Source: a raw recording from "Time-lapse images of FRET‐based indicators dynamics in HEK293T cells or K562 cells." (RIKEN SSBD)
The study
Clustered protocadherins are cell-surface adhesion proteins involved in neuronal self-recognition. Two separately transfected HEK293T populations were mixed and imaged live 24 h later (Olympus FV1000 confocal, 60x). One expresses mouse protocadherin γB2 with the FRET donor mTurquoise2 in extracellular domain EC1, the other γB2 with the acceptor Venus in EC5. Both lack the intracellular domain and have optimized linkers.

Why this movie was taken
It is one of a set of close-ups of single donor-acceptor cell contacts comparing original with optimized linkers and matched with mismatched protocadherins; this is a matched pair. Both panels show the same 27.6 x 7.2 µm field, one plane: top, cyan, donor (405 nm excitation); bottom, yellow, acceptor excited directly at 515 nm, not a FRET channel. 60 frames, about 1.06 s apart, 0 to 62.7 s. Between frames 10 (9.5 s) and 11 (10.7 s), a brief full-power 515 nm pulse was aimed at an undrawn 2.8 µm circle, about 84% from the left and 50% from the top of each panel, to bleach Venus. Donor brightening there would indicate FRET. Lightly smoothed, enlarged 3x, fixed contrast per channel; no drift or fading correction. Temperature unknown.

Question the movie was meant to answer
Does donor or acceptor signal change at the contact after the pulse, where, and how does it behave afterwards?

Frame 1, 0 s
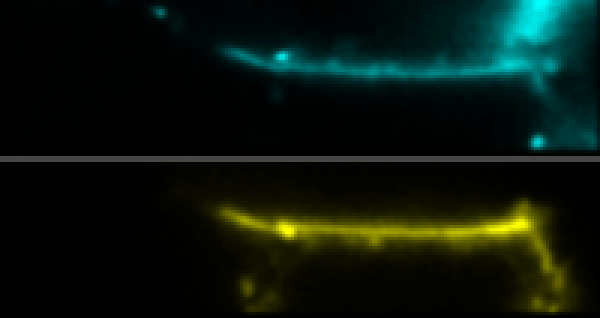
Two HEK293T cells are joined here by γB2 protocadherins that bind their own kind across the gap between the membranes. From structural work on clustered protocadherins, partners from opposing cells pair antiparallel through EC1-EC4, while cis dimerization through EC5-EC6 on each cell can link these pairs into a zipper-like lattice. Antiparallel pairing should bring mTurquoise2 in EC1 of one molecule near Venus in EC5 of its partner, close enough for the excited donor to pass energy to Venus. Without the intracellular domain, the proteins are held mainly by their extracellular and transmembrane parts.

Before the pulse, both proteins line the same contact, about 14 µm long. The donor cell probably lies above it and the Venus cell below, since Venus-bearing membrane turns downward at both ends. Venus is brighter along the contact than on those flanking membranes, consistent with trapping by trans binding, though two closely apposed membranes alone cannot account for it if only one cell makes Venus. The broad donor signal by the right end may be intracellular or obliquely cut membrane; puncta may be vesicles.

Overlap shows shared location, not molecular proximity. Bleaching Venus near the right end tests that: donors relieved of energy transfer should brighten there, and any Venus recovery would report exchange of molecules.

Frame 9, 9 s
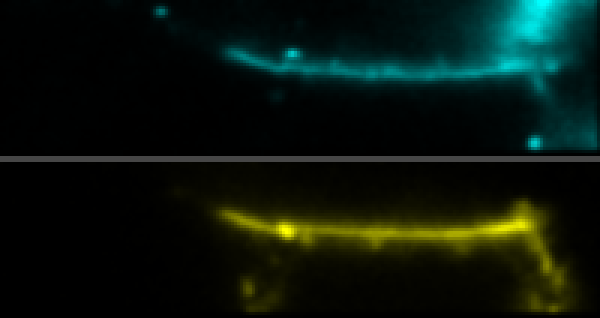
The γB2 contact holds steady over these 9 s before the pulse. Donor and Venus line the same stretch of membrane, with the same ends and no local gain or loss. This is what a standing population of adhesion molecules would look like, although individual molecules could still swap places without changing the total. Venus dims slightly along the contact, probably because repeated imaging bleaches it. That slow, broad loss is the baseline for judging the pulse.

The clearest movement is in the donor cell. A bright mTurquoise2 punctum just inside the contact wavers for about 5 s, then moves roughly 0.5 µm toward the brighter end of the junction. The bright Venus spot beside it stays put, so the two are not one structure. The donor punctum is probably a vesicle carrying γB2 through biosynthetic or endocytic traffic. So short a path cannot distinguish motor transport from confined diffusion.

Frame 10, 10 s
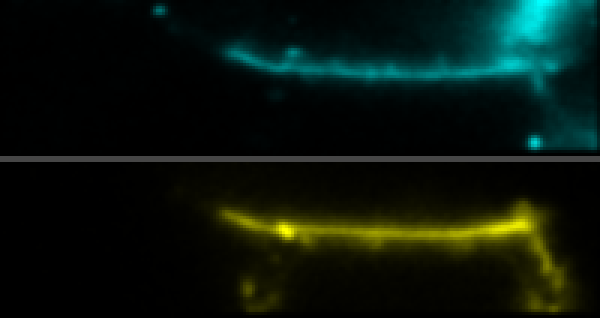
The γB2 contact is unchanged over this last second, and the pulse has not yet taken effect. Venus is still at full strength where the junction meets the downturned membrane, the region about to be bleached, and the donor there is also steady. This gives the final reference: any transfer from mTurquoise2 to Venus is still intact, so a later local donor gain can be compared with this level.

The one visible difference is in the donor cell, where the mTurquoise2 punctum just inside the contact dims while staying almost in place. A vesicle drifting slightly out of the thin optical plane would do this, and is the likeliest reading. Fusion with the plasma membrane is possible, but the membrane beside it shows no clear matching gain, and a single frame cannot settle it. The punctum lies far from the target, so its fluctuation should not be mistaken for a FRET response.

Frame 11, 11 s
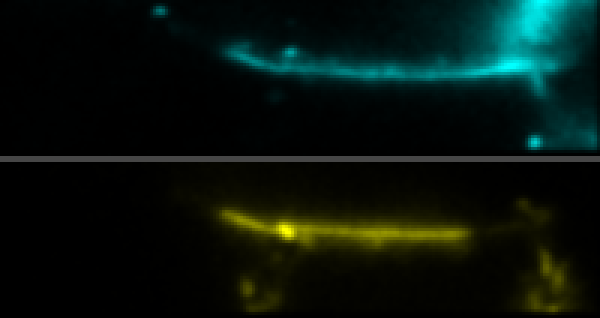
The γB2 molecules at the end of the contact have lost about nine-tenths of their working Venus, and the mTurquoise2 facing them brightens by about 30% within the same frame. Venus falls to a faint trace over the last 3.5 µm or so of the contact and about the first micrometre of the downturned membrane, slightly more than the aimed circle. The donor spur runs along that same top of the flank and also gains, so the junction probably turns the corner. Along the unbleached contact the gain tapers off, following the local Venus loss. This is the response expected if donor energy had been passing to Venus, and it corresponds to an apparent transfer of roughly a fifth to a quarter. It supports nanometre-scale proximity between EC1 and EC5 of opposing molecules, probably through trans pairing. The bright donor material nearby does not brighten, and mismatched contacts from the same set lose Venus without a donor gain, so movement or a bleached Venus product is an unlikely cause.

The Venus edge inside the contact is abrupt, but one second is too short to judge exchange.

The distant donor punctum has brightened again, making fusion unlikely and drift through the focal plane more plausible.

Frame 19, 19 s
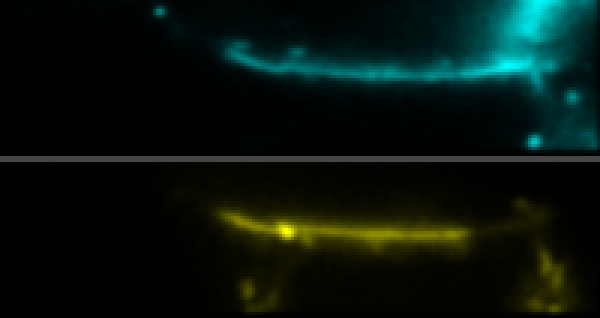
The bleached stretch of junction has not refilled: most γB2 molecules are staying where they were about 8.5 s after the pulse. Venus regains only about 2 to 3% of its earlier level within the first few seconds and then levels off. That small return comes along the whole stretch rather than from its edge, so it is more likely Venus leaving a reversible dark state, as fluorescent proteins can do after bleaching (PMC4169462), than molecules arriving. The boundary with unbleached Venus is still abrupt. A freely diffusing membrane protein would typically spread a micrometre or more in this time, so something holds most of this pool in place. Trans binding and cis links are candidates, but mismatched contacts from the same set stay unfilled as well, so trans pairing is not shown to be the cause. The missing intracellular domain makes cytoskeletal anchoring through that domain an unlikely explanation.

The mTurquoise2 gain at that end also persists, as expected if its acceptors stay bleached and are not replaced.

Donor-bearing vesicles keep moving. One punctum appears for about 6 s near the far end of the contact. Another enters beyond the spur at about 17 s and by 19 s has moved about 1 µm toward the junction, outside the bleached circle and without a Venus counterpart.

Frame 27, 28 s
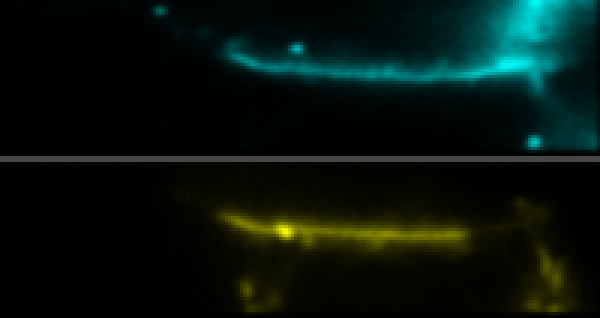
The γB2 molecules in the bleached stretch are still not being replaced about 17 s after the pulse. Venus there remains a trace, and its edge within the contact has neither moved nor softened. Free diffusion at 0.1 µm²/s would spread molecules nearly 2 µm in this time, so the effective mobility is far lower. That suits a bound or crowded pool. In HEK293 cells, the related γB4 lacking its intracellular domain builds an ordered zigzag array at contacts (PMC11830823), so a lattice is plausible, though the frames do not show one. Trans pairing cannot be the only restraint, because Venus-tagged γB2 facing a mismatched partner elsewhere in this set also stays unreplaced. The mTurquoise2 gain persists alongside it, as expected if donors there, whether the same molecules or newcomers, still face bleached acceptors.

Venus on the downturned flank changes shape slightly, and a faint strand may reach nearer the corner. Membrane shifting or some movement of unpaired γB2 could explain this.

Donor puncta differ in mobility. The one beyond the spur is gone by 20 s, probably out of focus, while another farther down stays fixed. The punctum just inside the contact sharpens by 27 s without a Venus change, fitting a vesicle entering focus.

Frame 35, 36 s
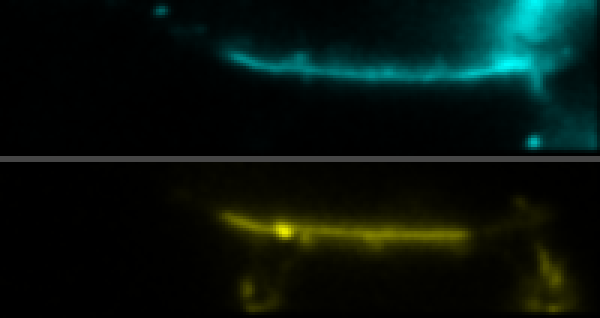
The donor-cell punctum just inside the contact is closing on the junctional membrane. Over about 8 s it covers roughly 0.4 to 0.5 µm, dims, and ends as a low bump joined to the mTurquoise2 line. This gradual approach fits a γB2-carrying vesicle reaching the plasma membrane, perhaps to dock and deliver new molecules. The approach is slow compared with typical sustained motor runs, so confined or tethered movement is plausible. Fusion is not shown: the membrane beside it gains no clear spreading signal, and drift out of focus could explain the dimming. mTurquoise2 is known to tolerate acid well, so even real fusion need not produce a flash.

The bleached junction remains unfilled about 25 s after the pulse, with the Venus edge still abrupt and the donor gain retained along the stretch. At the very corner mTurquoise2 begins to slip back, together with the donor material just outside it, so membrane moving out of focus is likelier there than a return of energy transfer. Any delivery by the donor cell would not refill Venus, which only the partner cell makes; that cell is not visibly replenishing this stretch by lateral exchange or new insertion.

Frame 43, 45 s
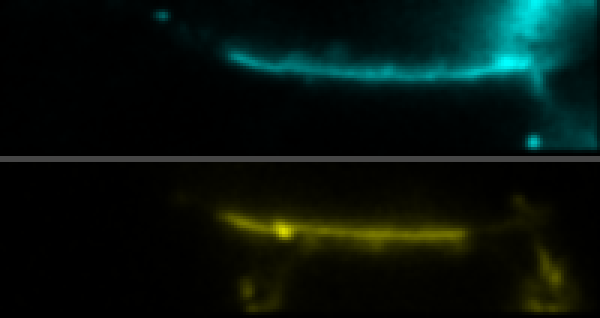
The γB2 molecules in the bleached stretch remain in place about 34 s after the pulse. Venus there is still a faint trace and its edge within the contact has not measurably advanced, while the mTurquoise2 facing it stays bright. With each extra second the ceiling on lateral mobility falls, so most of this pool probably stays put for longer than the movie has yet sampled. Slow insertion or exchange of a few molecules would be hard to see against the continuing imaging fade.

At the corner the donor gain has largely gone, although Venus has not returned there. The donor material just outside it thins at the same time, so the donor membrane is probably shifting out of the focal plane.

In the donor cell, the punctum that reached the junction lingers there as a low bump for several seconds, then is nearly gone by 45 s. The membrane beside it shows no clear gain, so delivery remains unproven; departure from the focal plane fits equally well. Faint donor material appears about 1.5 to 2 µm farther along from 40 s, probably another vesicle, though it could be the same one moving.

The bright Venus spot beneath dims no faster than the contact around it, so imaging bleaching is enough to explain it.

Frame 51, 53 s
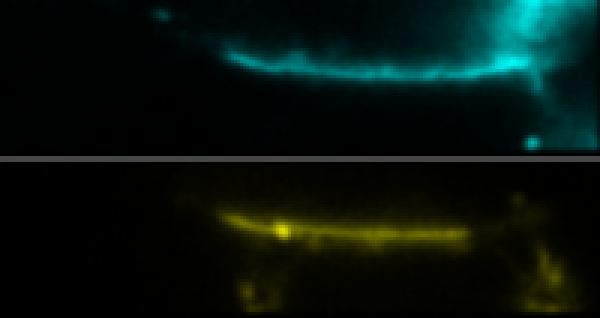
The donor cell's vesicle traffic now argues against fusion at the junction. The low mTurquoise2 bump, which had nearly faded, regains brightness at about 50 s at the same place and is still there at 53 s, while the fainter material about 1.5 to 2 µm along the contact has itself faded to a trace. These are therefore probably two separate vesicles. The first most likely left and re-entered the focal plane while lingering near the membrane, though a new arrival at the same site is possible.

The γB2 molecules in the bleached stretch still show no detectable replacement about 42 s after the pulse. The Venus edge has shifted by less than 0.1 µm and has not broadened measurably, so the effective diffusion of the visible pool is below roughly 0.001 µm²/s, far below that of typical free membrane proteins. The facing mTurquoise2 remains bright, as expected while acceptors there stay bleached, whether or not the donors have exchanged. A small mobile fraction could escape notice.

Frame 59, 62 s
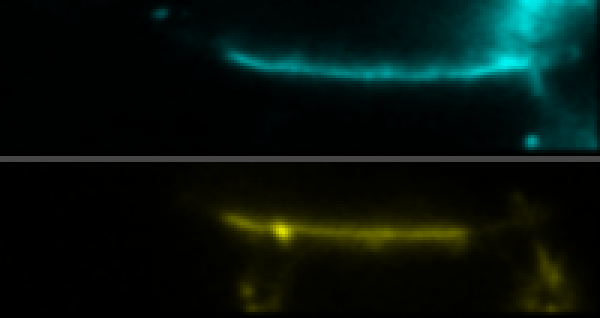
The Venus cell now shows movement of its own. A small Venus-bearing punctum, one like it having sat beside the bright Venus spot earlier in the movie, travels roughly 1 µm along the contact toward that spot between about 55 and 61 s, at about 0.2 µm/s, and by 62 s can no longer be separated from it. This could be a vesicle, but a faint strand from the flanking membrane shifts with it, so a membrane fold or tether sliding along the contact is equally plausible. No lasting brightening shows that the two fused. The donor has no matching punctum.

The γB2 molecules in the bleached stretch still show only a Venus trace about 51 s after the pulse, with an abrupt edge and bright facing mTurquoise2; at the corner spur the donor is back near its prebleach level. Movement inside either cell therefore coexists with a largely immobile pool. The movie supports energy transfer across matched contacts and little molecular exchange for nearly a minute, although lattice structure remains an inference.

In the donor cell, the low bump near the junction fades again, and a punctum leaves the bright material from about 58 s, moving outward at about 0.4 µm/s while dimming, as a transported vesicle would.

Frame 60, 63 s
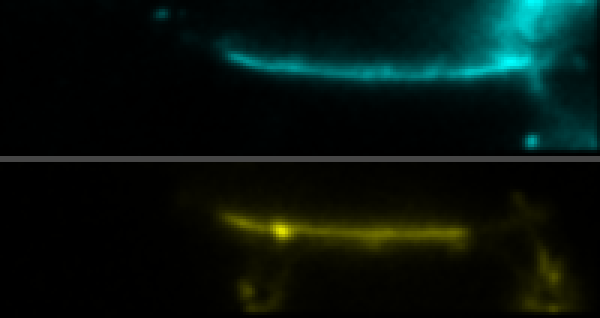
The γB2 junction ends the movie about 52 s after the pulse with no detectable exchange of Venus across its boundary. Its bleached stretch remains a faint trace beside a sharp edge, while the mTurquoise2 facing it stays bright. Venus-bearing γB2 in the partner cell is therefore largely immobile on this timescale. Trans binding and cis assembly may both contribute, but mismatched contacts in this set hold their Venus just as firmly without any donor gain, so immobility and energy transfer are separate findings. Only Venus reports mobility directly, because any donors arriving there would also face bleached acceptors and brighten.

On the donor side, the faint punctum that left the bright material moves roughly another 0.5 µm outward and dims within a second, continuing the same path, while the brighter one farther down stays fixed. This is probably one vesicle moving through and out of the focal plane. The junction gains nothing visible from it. The Venus cell's flank changes shape only slightly.

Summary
ΓB2 molecules on two HEK293T cells form a contact about 14 µm long. Antiparallel trans pairing, known from structural work, should bring EC1 mTurquoise2 near the partner's EC5 Venus. From 0 to 9.5 s the contact was steady apart from slight Venus fading. At 10.7 s, the first frame after the pulse, Venus had fallen to about a tenth over the last 3.5 µm of the contact and the top of the adjoining flank, and the facing mTurquoise2 was about 30% brighter.

Apart from a uniform return of 2 to 3% within a few seconds, probably photophysical, Venus-bearing γB2 then showed no replacement up to 62.7 s. Its boundary moved less than 0.1 µm and did not broaden, so the visible pool exchanges very slowly. Unbleached Venus faded by about a third from imaging.

Both cells stayed active meanwhile. A donor punctum, probably a vesicle, approached the contact between 28 and 36 s without visible delivery, and a low bump came and went there until about 60 s. A Venus punctum or membrane fold slid about 1 µm along the contact at about 0.2 µm/s near the end.

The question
The movie answers this clearly for the signals and largely for their cause. Between 9.5 and 10.7 s, Venus drops sharply in the bleached stretch and at the top of the adjoining flank. The donor brightens along the same stretch and the corner spur, tapering off where Venus survives. Along the stretch the donor gain lasts to 63 s, slightly reduced, and Venus does not refill. At the corner and spur the gain slips away from about 30 s without Venus returning, probably because donor membrane there leaves focus.

This supports FRET between matched γB2 molecules across the contact, with an apparent efficiency of roughly 22 to 24%, uncorrected for haze, residual Venus or unpaired donors. A Venus photoproduct, donor photoactivation or nearby bright material is unlikely to explain it: that material did not brighten, and three mismatched contacts from the same set lost Venus with almost no donor change. Two other matched contacts gained 50 to 60%. Linkers cannot be compared from these.

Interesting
1. Bleached Venus stays unreplaced for 52 s. I am confident of the slow exchange, less of its cause. Mismatched contacts, which show no donor gain, also stay unfilled, so trans binding to the partner cannot be the whole explanation. Cis assembly or crowding is possible: related γB4 lacking its intracellular domain forms ordered arrays at HEK293 contacts (PMC11830823). Bleach contact and free membrane separately, and compare trans- and cis-interface mutants.

2. A donor punctum reaches the contact and lingers without an evident local gain. Vesicles carrying γB2 may dock or be recycled there without fusing, or may simply leave focus. Confidence is low. Fast volumetric imaging with a pH-sensitive tag and Rab markers would help.

3. A bright Venus spot persists at the contact without a stable donor match. A smaller Venus punctum sits beside it from the start, fades at about 45 to 50 s, and it or another comes to lie against the spot late on. The spot could be an endocytic site, a membrane fold or a cis cluster within the Venus cell. I am sure it persists, but not what it is. Membrane dye, endocytic markers or correlative electron microscopy could distinguish these.

